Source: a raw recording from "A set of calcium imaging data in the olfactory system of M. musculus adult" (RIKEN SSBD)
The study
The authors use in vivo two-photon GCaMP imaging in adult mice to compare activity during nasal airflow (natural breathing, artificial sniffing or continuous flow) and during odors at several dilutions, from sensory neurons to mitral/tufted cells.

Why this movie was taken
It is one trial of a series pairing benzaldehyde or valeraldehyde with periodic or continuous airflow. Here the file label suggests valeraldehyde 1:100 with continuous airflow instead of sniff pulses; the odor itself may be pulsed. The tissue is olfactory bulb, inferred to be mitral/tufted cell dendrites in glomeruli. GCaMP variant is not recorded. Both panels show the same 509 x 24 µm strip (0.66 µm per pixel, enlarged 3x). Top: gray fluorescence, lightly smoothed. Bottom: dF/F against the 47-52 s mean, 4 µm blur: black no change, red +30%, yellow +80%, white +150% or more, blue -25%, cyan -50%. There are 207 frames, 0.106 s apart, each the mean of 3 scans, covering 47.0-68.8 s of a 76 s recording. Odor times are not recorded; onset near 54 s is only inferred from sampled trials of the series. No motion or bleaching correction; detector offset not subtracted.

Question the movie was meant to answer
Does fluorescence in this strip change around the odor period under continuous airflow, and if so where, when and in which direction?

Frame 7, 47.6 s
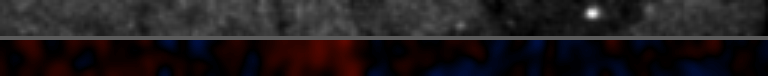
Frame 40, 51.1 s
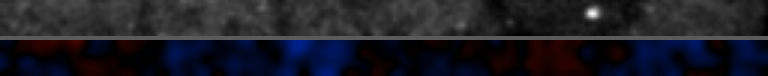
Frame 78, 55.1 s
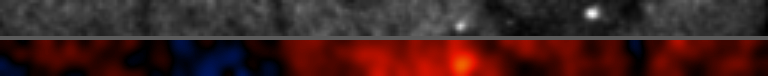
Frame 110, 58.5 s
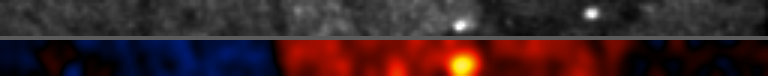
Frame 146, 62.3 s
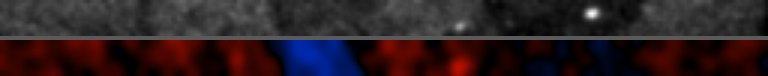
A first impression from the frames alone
The small body seems to miss the first pulse and joins from the second. The larger tuft's first event (about 54.6 s) is its strongest, above 150%. In the kymograph this first event looks nearly uniform along the line through the body. By 55.0 s the spot is back near reference with the tuft. From 55.1 s the body stands out, and at 55.7 s it stays bright while the tuft has fallen. A cell that clears calcium over about two seconds should have kept a residue if it had fired strongly on pulse one. The notes say it follows each cycle, which this weakens. Inference: recruitment may need summed input, or strong early inhibition may veto the first pulse. The colour scale saturates at the first peak, so the unsaturated trough is the better evidence.

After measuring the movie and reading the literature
A bright spot grows from the second pulse
In one mouse's smell-processing center, a small cell-like spot gave only a weak, brief calcium signal at the first odor pulse, although the tissue around it responded strongly, and from the second pulse it became bright and stayed lit, in both of two trials.

The needed test comes first: single against repeated pulses of one odor at matched strength is not in this dataset, so the cause stays open. And one claim came out against the first reader: the spot probably does not miss the first pulse.

Mitral and tufted cells fill each glomerulus with a tuft of dendrites, and a strip through it mostly shows their summed calcium. At the tuft's edge sits a spot about 6-7 um across, a small cell body or thick process. At the first valeraldehyde pulse, a fit of the spot's own shape finds a compact signal in 2 of 2 trials, 0.5-0.7 of the reference, above the controls, gone within about 0.4 s. Because the spot is brighter at rest, some of this may be tuft signal.

What is nearly missing is the lasting response. Between pulses one and two the spot's excess is +3.5 and +3.7; between two and three it is +31.8 and +42.8, and all 16 later troughs in the two trials stay far above control patches. First troughs are unclipped and the marker does not move. In the repeat, pulses one and two of the tuft are equal, so a stronger first pulse is not required. Averaging three scans could blur a brief first transient, but could not create the lasting step.

Four other trials bear on cause. When airflow activity returns after benzaldehyde, the spot responds weakly and briefly to the first pulse and more strongly to the next two, in 2 of 2 trials; tuft pulses grow too, so drive and history are mixed. In 2 of 2 trials with one long benzaldehyde event there is no lasting recruitment despite two to three times the tuft signal of the first two valeraldehyde pulses. That benzaldehyde may suppress the spot cannot be excluded. Summed tuft signal alone therefore does not set recruitment.

The best reading is a distinct element whose response grows and lengthens on repetition. Early inhibition is now less likely, since a first response is probably present. Indicator cooperativity with equal calcium steps falls short in the models tried, but may contribute.

The nearest paper opened, PMC8059884, shows facilitation over successive inhalations in whole glomeruli; PMC6397952 has mitral/tufted cells that ignore the first sniff but respond to a later step. What is left is a local example: one spot, with a fainter second one, in a single field of one animal. The likely source paper could not be opened.

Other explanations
1. Early inhibition at a strong onset vetoes the first response (about 12%, lowered). For: weak airflow pulses evoke more body signal per unit of tuft signal than strong odor onsets. Against: a probable first-pulse component is there; in 116 an equally strong second pulse recruits; nothing here reports inhibition.
2. Indicator cooperativity (about 12%). A Hill model with equal calcium steps (n 2.3-3, decay 1.0-2.9 s) gives first/second trough ratios of 0.17-0.45 against 0.09-0.11 seen, and its lowest ratios predict much more later growth. Few parameters tried, and equal steps are an assumption; it may contribute.
3. Other input than this tuft, starting later (about 12%). It follows the tuft's cycles in periodic trials, which weakens this.
4. Motion, focus or display artefact (about 4%). Against: stable marker, unclipped first troughs, repeat.
Processing: averaging 3 scans (0.106 s) and light smoothing cannot make a signal that lasts through eight troughs in one place and is missing after pulse one. They can blur a very brief first transient, and smoothing plus out-of-focus light can mix tuft signal into the spot. The colour panel's blur and saturation hide the first peak; it was not used for numbers. The strip is one plane, so what the spot connects to is not seen.
The first reader's logic that a residue must remain is unsafe: decay after long trains is 1.5-2.9 s, but the first small airflow response largely clears in about 0.3 s.

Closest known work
NEAREST: PMC8059884 (opened): successive inhalations of odor give facilitating, adapting or suppressive glutamate signals on mitral/tufted dendrites, matched by calcium; the authors suggest progressive entrainment of external tufted cells. Same: facilitation over samples. Differs: whole glomeruli. Left as new: one spot growing from pulse two while the tuft around it is already strong at pulse one.
PMC6397952 (opened): 7 of 28 mitral/tufted responses to an upward concentration step did not respond to the first odor sniff. Differs: recruitment there follows a concentration increase.
PMC8578712 (opened): adaptation and facilitation across inhalations, altered by blocking multisynaptic pathways; glomerular input only.
PMC3578271 (opened): juxtaglomerular ON, OFF and inhibited cells near their parent glomerulus; no first-pulse failure in the passages read.
PMC6597857 (opened) and PMC8127944 (opened): nothing on this in the passages read.
Eiting and Wachowiak 2020 and Diaz-Quesada 2018, cited in PMC8059884 for repeated inhalations, were not found by search and not read; they may show single-cell cases.

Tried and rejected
A complete miss of pulse one: not supported by the footprint fit. Ring subtraction at the first peak: undecided against tuft texture. The footprint fit during benzaldehyde, run as a tuft-only control: it is also about 0.5 early, near the largest control, so it does not cleanly separate tuft from body; at ring +11 to +15 on the falling side it is -0.01 to 0.07, against 0.24-0.35 in the first valeraldehyde pulse. A fall in ring-subtracted signal at benzaldehyde onset in periodic trials: not used, body near the display ceiling. A plain input-sum threshold: not sufficient. The second spot in other movies: no benzaldehyde continuous-flow recruitment. A check failed and was rerun as 32.

